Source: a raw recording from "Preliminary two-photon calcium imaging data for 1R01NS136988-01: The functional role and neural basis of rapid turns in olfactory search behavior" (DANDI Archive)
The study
In the fruit fly's central complex, GLNO neurons relay self-motion information through the paired noduli to the EPG compass neurons, which track heading. The authors image left and right GLNO neurons in tethered flying flies during mechanical or visual stimulation simulating rotation at different speeds, to ask how mechanosensation contributes to estimating self-rotation during rapid flight turns (saccades).

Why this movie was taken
It is one of many recordings in the collection, a mechanosensory session from a 3-day-old female Drosophila (sub-06; UAS-GCaMP7f;UAS-tdTomato x Gal4-R76E11). The two noduli lie one above the other; which is the fly's left is not stated. Left panel: GCaMP7f, brighter with calcium. Right panel: tdTomato, activity-independent reference, same field. The file's channel labels appear swapped, so channels were assigned from their dynamics. Excerpt of raw frames 380-1321 of 2275 (about 15.7 Hz), 6 averaged per frame, so about 0.38 s per frame for 59.67 s. Background was subtracted and the image smoothed; contrast is fixed separately per panel; motion and bleaching were not corrected. Stimulus times, wing movements and scale are not given.

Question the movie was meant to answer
Does calcium in the GLNO neurons of the two noduli change during a mechanosensory session, and do the two sides behave alike or differently?

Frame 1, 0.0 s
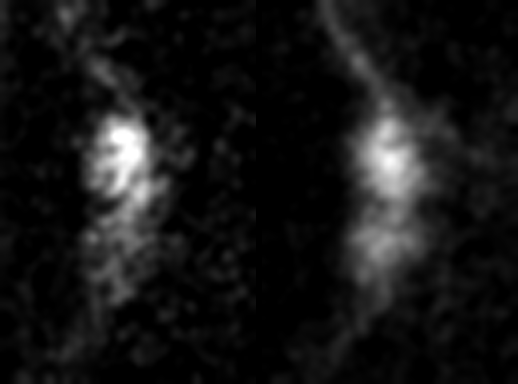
GLNO neurons carry self-rotation signals into the noduli, paired neuropils of the fly's central complex. In other work, their dendrites lie in the gall and lateral accessory lobe, and their axon terminals contact PEN neurons in the noduli. PEN cells in turn push the EPG heading bump around its ring, so an imbalance between left and right GLNO input could tell the compass which way, and how fast, the fly is turning. This session asks whether mechanical input, the kind that could report fast flight saccades, alters calcium in these terminals.

Both noduli are filled with labelled arbors, and tdTomato also reveals a thin neurite bundle reaching each one from its outer end. Calcium already looks unequal: GCaMP7f is strong and patchy in the upper nodulus but weak in the lower. tdTomato is brighter in the upper nodulus too, so more labelled membrane or better focus explains part of this. The GCaMP7f imbalance looks steeper, suggesting that the upper terminals are probably more active now, although background subtraction can exaggerate weak-signal differences. One frame cannot separate a stimulus response from a standing bias, and the fly's left and right remain unassigned.

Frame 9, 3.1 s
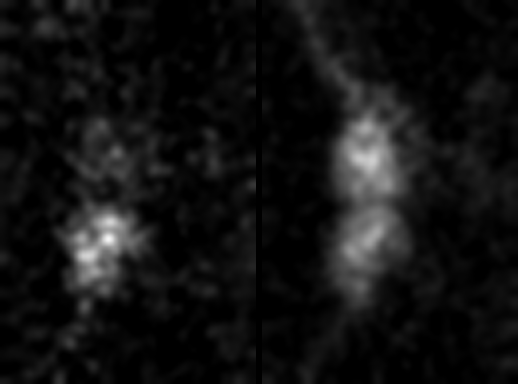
The two GLNO populations swap dominance: calcium falls in the upper nodulus, then rises in the lower. GCaMP7f in the upper terminals, bright through 0.8 s, fades over about one and a half seconds, leaving both sides dim from 2.3 to 2.7 s; by 3.1 s the lower terminals have lit up across their whole arbor. So the starting imbalance was not a fixed bias in expression or focus. tdTomato dims somewhat as a brief sideways tissue shift begins at 2.7 s and reaches its extreme at 3.1 s, but both noduli stay visible with the upper still at least as bright, so movement alone cannot reverse the GCaMP7f balance.

The fall probably combines waning drive with calcium clearance and sensor decay, while the lower side's rise within one frame interval suggests a fresh burst of input. Opposite changes on the two sides are what a signed rotation signal would give, perhaps after a change in turn direction. The tissue shift fits a stimulus or fly movement, but neither was recorded here.

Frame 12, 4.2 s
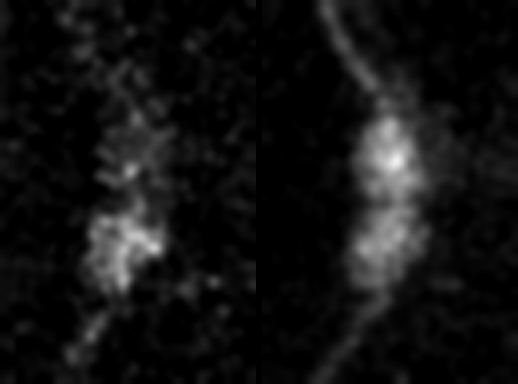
The lower GLNO terminals hold the calcium advantage they gained at 3.1 s, while the upper terminals stay weakly active. GCaMP7f remains raised across most of the lower arbor through 4.2 s. Its brightest spots soften after 3.4 s, but this decline is small beside the flicker and tissue movement. Because the upper nodulus is still the brighter of the two in tdTomato, the reversed balance again reflects activity rather than labelling or focus.

A burst lasting more than a second probably means continuing input, such as a sustained rotation signal. Slow calcium clearance and GCaMP7f decay after a brief burst could also stretch it. Calcium signal also appears along the neurite bundle entering the lower nodulus, clearest at 3.4 s, as expected if spikes carry the signal to the terminals. However, tdTomato sharpens in both bundles too, so better focus could explain this, as well as the slight reappearance of GCaMP7f in the upper arbor.

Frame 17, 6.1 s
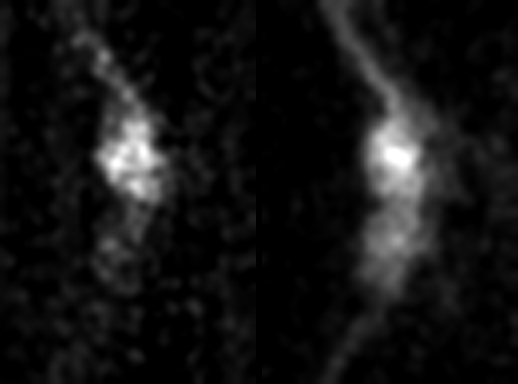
The GLNO populations swap back: calcium collapses in the lower nodulus as it builds in the upper. GCaMP7f in the lower terminals drops to a faint level by 4.6 s, just as the upper arbor lights up. The upper signal peaks around 5.4 s and remains high at 6.1 s. tdTomato changes far less in either nodulus, so focus cannot explain the reversal.

The lower side's sharp fall shows that calcium clearance and GCaMP7f decay can be fast here. This favours continuing input over slow decay as the reason its burst lasted, and probably makes waning drive the main cause of the earlier slow upper decline. Calcium also brightens along the upper neurite bundle and fades in the lower one, strengthening the case that the bundle signal is activity.

A second opposite switch supports push-pull coding of turn direction. Oppositely tuned inputs or mutual inhibition could produce it; the timing here cannot separate them.

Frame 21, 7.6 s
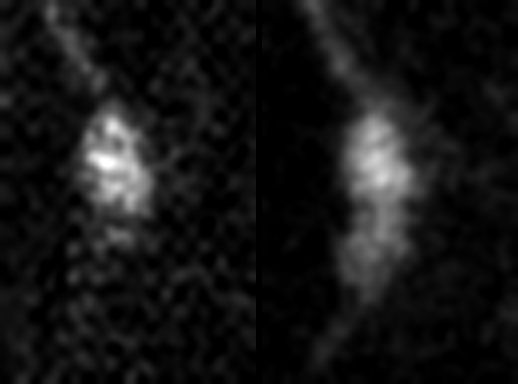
The upper GLNO terminals keep the advantage they regained at 4.6 s, and the lower terminals stay quiet, so the push-pull pair holds one state for about three seconds. GCaMP7f in the upper arbor softens around 6.9-7.3 s but is strong again at 7.6 s, even though tdTomato has dimmed in both noduli as the tissue makes another sudden sideways shift, in the same direction as at 3.1 s. Loss of focus therefore cannot explain the persistence, and renewed or continuing drive is more likely than leftover calcium, given how fast the lower side cleared earlier. The dip itself is too brief to count as a separate response.

The lower arbor's faint GCaMP7f sinks close to background by 7.3-7.6 s while tdTomato still shows its terminals, so these neurons are probably near their low-calcium state. Whether they are inhibited or simply undriven cannot be told. Calcium signal also remains in the upper neurite bundle but not clearly in the lower one, matching the terminals. A sustained turn signal would fit, but so would a lasting internal bias between the sides.

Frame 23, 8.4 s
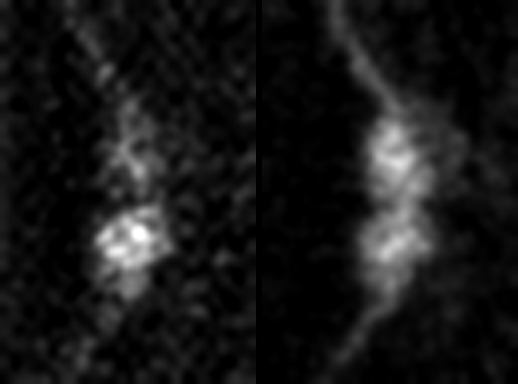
The GLNO populations switch a third time, with calcium falling in the upper nodulus as it rises in the lower. At 8.0 s both arbors carry similar, intermediate GCaMP7f; by 8.4 s the lower terminals are bright and only faint strands of calcium signal remain in the upper. The tdTomato channel also brightens in the lower nodulus but not in the upper. Part of that is the tissue returning from its shift at 7.6 s, but the channel also rose in the upper nodulus during that side's burst at 5.4 s, so it probably carries a little GCaMP7f signal. The upper fall, with tdTomato still bright there, is a real drop in calcium. The upper neurite bundle also loses GCaMP7f even as its tdTomato sharpens.

Unlike the first switch, when both sides were dim in between, the lower side rises before the upper has cleared. Sensor decay and averaging within a frame could create that overlap, so it does not rule out mutual inhibition. The lower burst again comes with or just after a tissue shift, as at 3.1 s, which fits a recurring stimulus or body movement accompanying the switch. The repeated reversal makes a lasting internal bias less likely than a signed turn signal.

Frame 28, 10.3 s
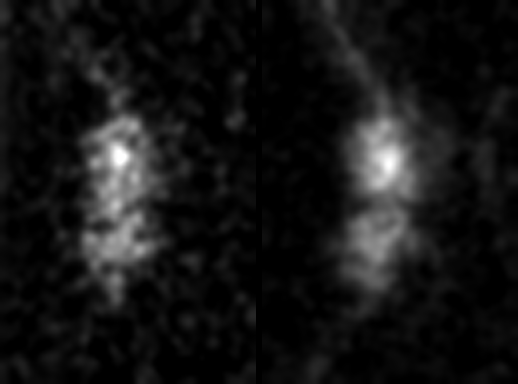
The GLNO populations leave the one-sided state: calcium drains from the lower terminals, the two sides meet at a low level, then both become active together with the upper side ahead. GCaMP7f in the lower arbor fades stepwise from 8.4 to 9.6 s, more slowly than its collapse at 4.6 s, so waning drive is likelier than an abrupt shut-off. The upper terminals, nearly silent at 8.8 s, have already recovered slightly when the sides match at 9.6 s, and they light up by 9.9 s. The lower arbor rebounds too, to about 70% of its 8.4 s level by 10.3 s. tdTomato persists in both noduli, so focus cannot explain the main changes.

The match at 9.6 s is a dim crossing and not a full silence like that at 2.3-2.7 s, so by itself it says little about mutual inhibition. The joint activity that follows does argue against a strict flip-flop. It suggests that a common input, perhaps arousal or flight state, adds to the signed signal, or that turn drive is weak. The upper bundle's GCaMP7f brightens slightly at 8.8 s while its terminals are dark, but its tdTomato sharpens as well, so single-frame bundle signal is only a rough activity readout.

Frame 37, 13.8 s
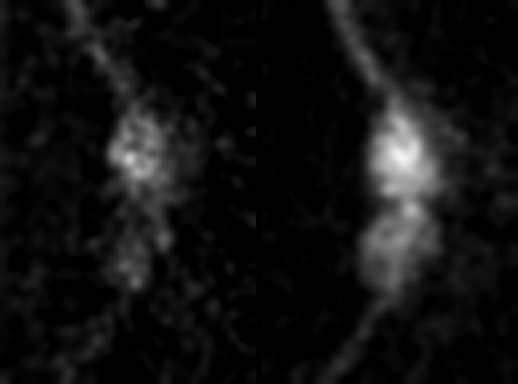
The GLNO pair returns to opposed activity and completes a full cycle in under three seconds. GCaMP7f in the upper terminals peaks at 10.7 s as the lower arbor weakens. The balance then slides across, with both sides intermediate at 11.5 s, the lower ahead at 12.2 s, and the upper nearly silent at 12.6 s. By 13.0 s it has flipped back, with the upper arbor bright and the lower reduced. tdTomato stays strong in the upper nodulus throughout, so its silence and recovery are changes in calcium.

The gradual crossing fits a graded balance better than an all-or-none switch, perhaps because turn drive waned and reversed slowly; the fast return suggests an abrupt new input. The joint activity at 10.3 s was brief, which weakens my suggestion of a lasting common input. By 13.8 s calcium has eased on both sides, with the upper still ahead, probably as drive subsides. Lower-dominant phases recur at uneven intervals, so these frames show no obvious fixed rhythm.

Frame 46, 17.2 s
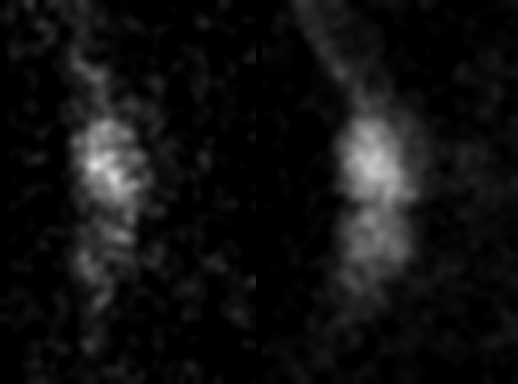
The upper GLNO terminals fire another burst, hand a moderate lead to the lower side, then take it back. At 14.9 s GCaMP7f in the upper arbor jumps while the lower is nearly silent, so the easing at 13.8 s was a lull and not the end of the drive. Upper calcium then falls, and the lower terminals lead from 16.4 to 16.8 s, peaking at about two thirds of their 8.4 s level. tdTomato stays strong in the upper arbor, so this is a graded drop in calcium, probably a weak or brief reversal of turn drive.

By 17.2 s the upper terminals have rebounded within about one frame interval while the lower keep moderate calcium. The tissue has shifted sideways and tdTomato has dimmed, so better focus cannot explain the rise. This joint activity resembles 10.3 s, making a transient shared input plausible again, though lingering calcium on the lower side could also produce the overlap. The shift at 7.6 s also caught the upper side bright, just before a lower burst, whereas at 3.1 s the lower side was already rising. Movement therefore seems to come near these reversals, but the side that is bright at the moment of the shift varies.

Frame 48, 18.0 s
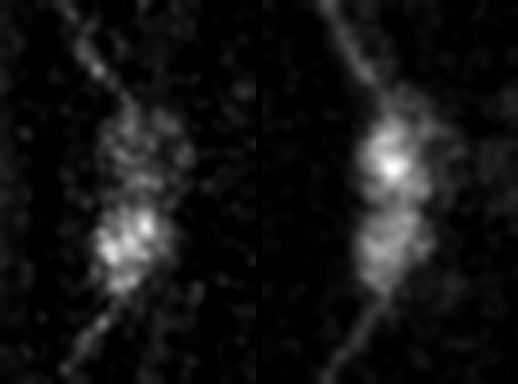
The GLNO balance swings back to the lower side in under a second, so the upper rebound at 17.2 s was a brief burst and not the start of a new sustained phase. By 17.6 s GCaMP7f in the lower arbor is already ahead, and by 18.0 s the lower terminals are bright and the upper weak. tdTomato brightens, most in the lower nodulus, as the tissue returns from its shift. Better focus may therefore add to the lower rise, but the upper fall is a real loss of calcium.

Because the lower side climbs onward from its moderate level at 17.2 s, lingering calcium alone no longer explains that overlap. Its drive was probably continuing or building while a short upper burst was superimposed, as overlapping inputs or a rapid turn correction might produce. As at 7.6-8.4 s, the sequence runs from a tissue shift with the upper side bright to a lower burst within a second, so movement and reversal may be linked. Both bundles reappear in GCaMP7f and tdTomato together, so their return says little about activity.

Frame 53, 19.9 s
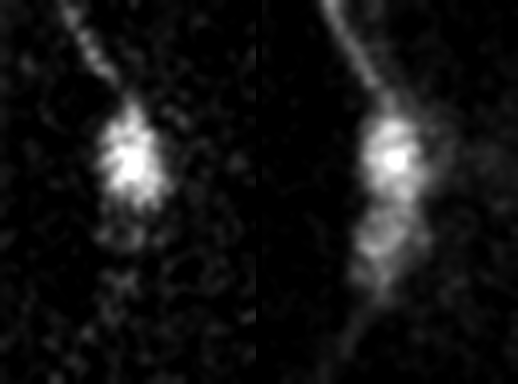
The GLNO pair reverses again, with the upper terminals taking over and building to one of their strongest calcium levels so far while the lower side falls nearly silent. The lower arbor holds its burst through 18.4 s. By 18.7 s the upper is modestly ahead in GCaMP7f, and by 19.1 s it clearly dominates. The upper rise and lower fall begin within the same frame interval, with no shared quiet as at 2.3-2.7 s. That fits an abrupt reversal of signed drive, through either opposite inputs or mutual inhibition.

The tdTomato channel rises by about a fifth in the upper nodulus and falls by a similar modest amount in the lower. Opposite changes in one plane are not what a focus change would give, and they follow each side's calcium, so a little GCaMP7f signal in that channel is the likelier cause; the GCaMP7f changes are several times larger. The tissue barely shifts during this handover, so large movement is not needed for a switch. The upper side's further gain at 19.9 s probably reflects continuing drive.

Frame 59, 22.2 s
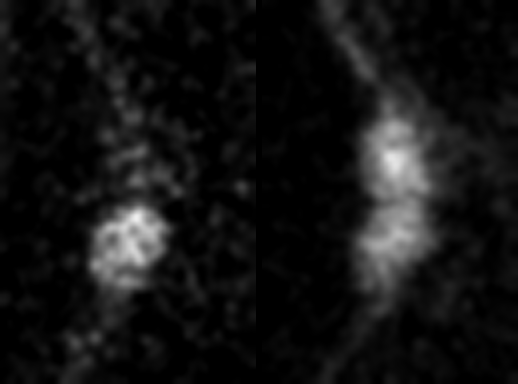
The upper GLNO terminals wind down gradually, both sides go dim, and then the lower side bursts. GCaMP7f in the upper arbor is still strong through 20.7 s, then falls stepwise to a faint level by 21.8 s, when the lower arbor is only slightly raised. By 22.2 s the lower terminals are bright throughout. tdTomato gains modestly in the lower nodulus and barely changes in the upper, too little to explain the reversal.

This resembles the first switch, at 0.8-3.1 s, but without a tissue shift. The lower side stays quiet through most of the upper decline, so simple release from inhibition would have to be delayed or thresholded; fresh drive to the lower side is likelier. Switches can thus be immediate, as at 18.7 s, or in two steps, perhaps as one turn signal wanes before the next begins. Strong lower bursts have so far peaked at about 3.4, 8.4, 12.6, 18.0 and 22.2 s, four to five and a half seconds apart, but weaker ones near 10.3 and 16.4 s fall between them. A loosely repeating stimulus or turning pattern is possible, without a fixed rhythm.

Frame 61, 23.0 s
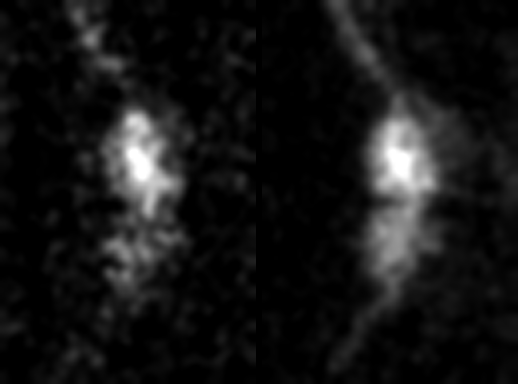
The GLNO balance snaps back to the upper side, making the lower burst at 22.2 s a transient lasting under a second. By 22.6 s GCaMP7f has climbed from faint to bright in the upper terminals while the lower arbor has dropped to an intermediate level; by 23.0 s the upper is brighter still and the lower weaker. The tdTomato channel brightens in the upper nodulus and softens in the lower, following each side's calcium as before, so slight GCaMP7f leak is a likelier cause than focus, and it cannot account for so steep an upper rise. The brightest upper core sits where tdTomato is always brightest, so it probably marks dense membrane and not a separate hotspot of activity.

The lower calcium outlasts the handover, as a brief burst followed by clearance and sensor decay would produce. This switch therefore resembles the first only in its onset: the earlier lower burst lasted over a second. A short turn signal with rapid reversal or rebound is plausible. Lower-side phases vary in length, which argues against a regular stimulus cycle.

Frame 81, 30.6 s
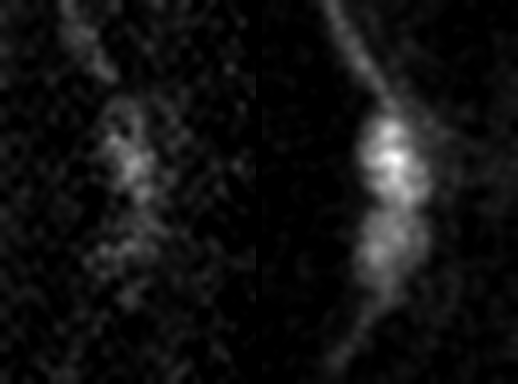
The GLNO pair passes from joint activity through an upper-side phase into shared quiet, then the upper side bursts again. At 24.1 s both arbors are active, the lower matching the upper despite its weaker labelling, so its drive returned after the decline at 23.0 s. From 24.5 to 25.6 s the upper terminals dominate. Their GCaMP7f then fades until both sides are nearly silent from 27.2 to 27.9 s, while tdTomato persists in both noduli, so calcium really fell.

This quiet ends differently from those at 2.7 and 21.8 s: the lower side manages only a small rise at 28.3 s, less than half of a full burst, before the upper terminals take over from 28.7 s and peak at 29.1 s. Silence therefore need not precede a full reversal; probably turn drive lapsed and then resumed mainly with the same sign. By 30.6 s both sides are weak again despite sharp tdTomato, so the new burst lasted only about a second. No strong lower-side takeover occurs between 24.1 and 30.6 s, which argues against a fixed four-to-six-second rhythm.

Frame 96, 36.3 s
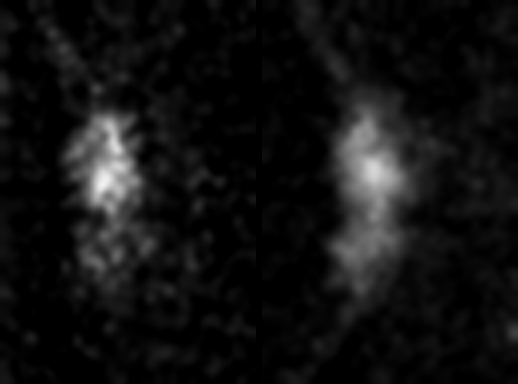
The lower GLNO terminals break the quiet with a burst of about a second, then the upper side takes over and holds the lead for just over four seconds. GCaMP7f fills the lower arbor at 31.0-31.4 s and nearly vanishes from the upper; by 32.1 s this has reversed, while tdTomato changes far less. The quiet at 30.6 s thus led into a reversal, as at 2.7 and 21.8 s. The lower side's return, about seven seconds after 24.1 s, shows it was not disengaged but restores no regular rhythm.

Upper calcium sags at 33.7 s and rebuilds to a strong peak at 34.8 s, so repeated or fluctuating drive of one sign is likelier than a single decaying response. The saturated core again matches the tdTomato peak, so it probably marks dense membrane.

At 36.3 s the upper terminals brighten again although tdTomato dims in both noduli, and the lower recover modestly, as the tissue makes a large sideways shift. This resembles 17.2 s, so body movement may bring a weak shared input on top of the signed one, or may accompany the start of a reversal.

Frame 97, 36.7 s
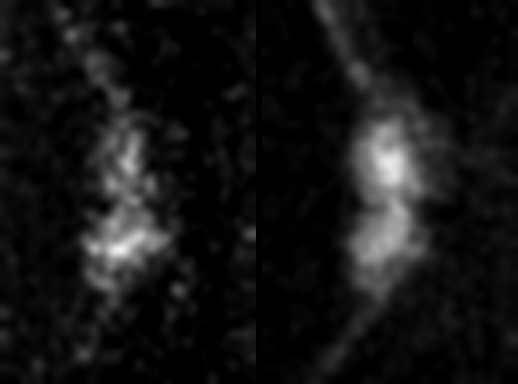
The GLNO balance tips to the lower side within one frame interval, ending an upper-side phase of just over four seconds. GCaMP7f fills most of the lower arbor by 36.7 s, while the upper terminals fall to an intermediate level. tdTomato sharpens in both noduli as the tissue swings back, so better focus probably adds to the lower rise. It cannot explain the upper drop, which is a real loss of calcium.

The modest lower activity at 36.3 s now looks more like the start of this takeover than a weak shared input. The same sequence, a tissue shift with the upper side bright and then lower dominance, ran from 7.6 to 8.4 s and from 17.2 to 18.0 s. Body movement may therefore accompany a turn reversal, though cause and effect cannot be separated here. The remaining upper signal could be sensor decay, averaging across the switch, or drive that has not fully stopped. Both bundles sharpen in tdTomato, so their GCaMP7f says little about activity.

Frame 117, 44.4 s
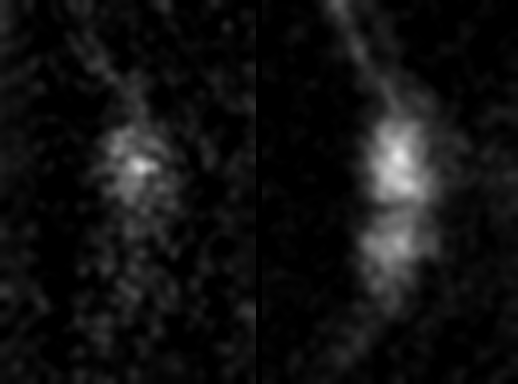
The GLNO pair runs through another cycle, upper to lower and back, then settles into weak upper-side activity. The lower takeover at 36.7 s lasted about a second: by 37.9 s the upper terminals lead while the lower keep intermediate GCaMP7f, and from 38.6 to 39.4 s the upper arbor is very bright and the lower nearly silent. The upper side eases by 40.5 s, then loses about three quarters of its remaining signal in one frame interval at 40.9 s, just as the lower begins to rise. The lower burst is strong by 41.3 s and lasts until 42.5 s. A large tissue shift accompanies the switch and dims tdTomato by about a quarter in both noduli, too little to explain the upper loss and opposite to the lower rise, so these are calcium changes.

The simultaneous fall and rise fits an abrupt reversal of signed drive, through opposite inputs or mutual inhibition, and again links movement to a lower burst. By 43.2 s both sides are weakly active, and by 44.4 s only the upper clearly is. Such a modest return, soon after a strong peak, suggests weaker turn drive more than bleaching. Lower bursts peaking near 31.0, 37.1 and 41.7 s are about six and five seconds apart, a loose recurrence at most.

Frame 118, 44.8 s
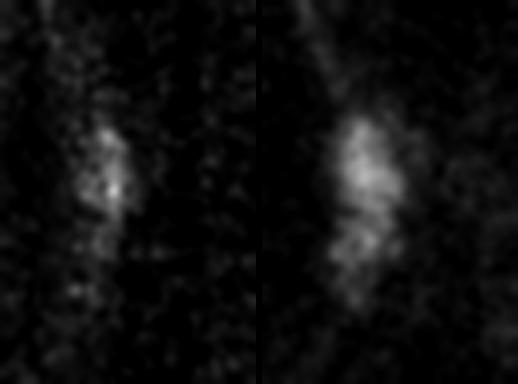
The GLNO balance barely changes while the brain makes its largest shift so far: the upper terminals keep their modest calcium lead and the lower stay weak. Both noduli move together and tdTomato dims in both, so tissue motion or a focus change is the main event. GCaMP7f in the upper arbor persists despite that dimming, which suggests its weak drive continues. Its patchier pattern probably reflects a different slice through the arbor, not newly active terminals.

Faint GCaMP7f near the border and within the lower arbor hints at a slight rise there, but it is hardly above the flicker. Similar shifts at 3.1, 7.6, 17.2, 36.3 and 40.9 s each came with a lower-side takeover or less than a second before one, so the fly may be moving or receiving a stimulus as a reversal begins. For now, this shift shows only that such movement need not bring an immediate change in GLNO calcium.

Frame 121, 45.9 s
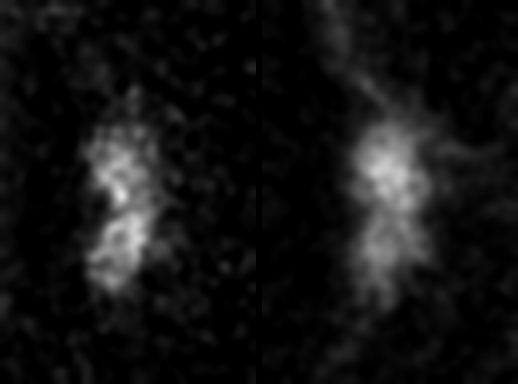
The lower GLNO terminals go from near silence to a strong burst in under a second, joining the upper side without silencing it. Upper GCaMP7f strengthens at 45.1 s while the lower arbor is almost dark, so the faint lower rise at 44.8 s was not the start of this burst. The lower side begins to recover by 45.5 s with the tissue still displaced, and by 45.9 s the lower arbor is bright and slightly ahead. tdTomato in the lower nodulus regains about a third as the tissue settles, while GCaMP7f there nearly triples, so focus can only be a minor part of the burst.

The upper arbor keeps substantial calcium, which sensor decay after its recent activity could partly explain. Overlapping drive to both sides, as may have occurred at 24.1 s, is also plausible, so silencing of one side need not come before activation of the other. The burst follows the large tissue shift by about a second. All six large shifts so far, at 3.1, 7.6, 17.2, 36.3, 40.9 and 44.8 s, have met a strong lower burst with or within about a second of them, although other lower bursts came without one. A shared cause, such as a stimulus or an active turn, is probable but was not recorded.

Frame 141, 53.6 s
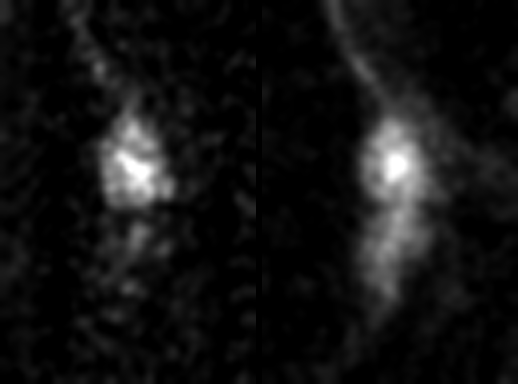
The GLNO pair passes through one more full cycle, with two lower bursts between strong upper ones. The upper terminals surge at 46.3 s to a level matching their highest so far while the lower fall back, so the lower burst at 45.9 s was brief. The upper calcium that persisted through it therefore probably reflects continuing drive more than sensor decay. Upper GCaMP7f then fades until both sides are modest at 48.6 s. The lower takes the lead for about two seconds, first moderately at 49.0-49.3 s and then, after a dim match at 50.1 s, in a short strong burst at 50.5 s as the upper arbor becomes faint. Its upper tdTomato stays stronger than the lower's, so this is a true reversal of calcium.

From 51.3 to 52.0 s both sides are quiet with tdTomato intact, so drive to both probably lapsed. The upper arbor then rebuilds from 52.4 s to a strong level at 53.2-53.6 s while the lower drops. The brightest spot lies over the dense tdTomato core, but calcium is high across the arbor. Such a strong late response shows that bleaching has not masked the signal. The burst at 50.5 s comes without a large tissue shift, so movement is not required for a lower takeover.

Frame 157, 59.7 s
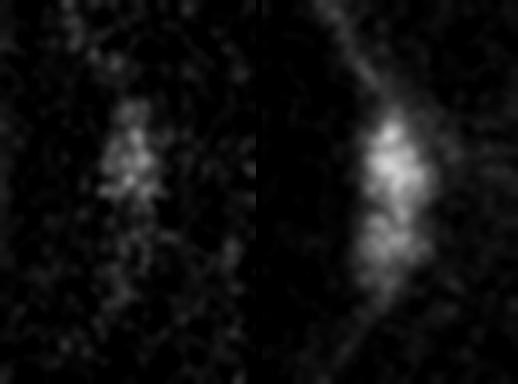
The GLNO pair trades the lead in quick succession, then gives one more strong upper burst before subsiding. Upper calcium falls until both arbors are similar at 54.7 s. The lower terminals burst strongly at 55.1 s, the upper regain the lead at 55.5 s, the lower burst again at 56.2 s, and the sides match at 57.0 s. From 57.4 to 58.9 s the upper terminals are intensely active and the lower faint. tdTomato changes far less, so these are calcium changes. Four changes of lead in about two seconds show that the drive to each side can reverse almost as fast as the averaged frames can follow; rapid alternating turns or corrections would fit, but turns were not recorded.

By 59.7 s the upper arbor is only weakly active and the lower nearly silent. The tissue has drifted slightly and the tdTomato core has softened, but both arbors remain well labelled, so drive has probably waned.

Across the excerpt, calcium changes on both sides, mostly in opposition, with shared quiet and overlap. That fits graded, signed turn coding, but without stimulus or wing records a mechanosensory cause remains unproven.

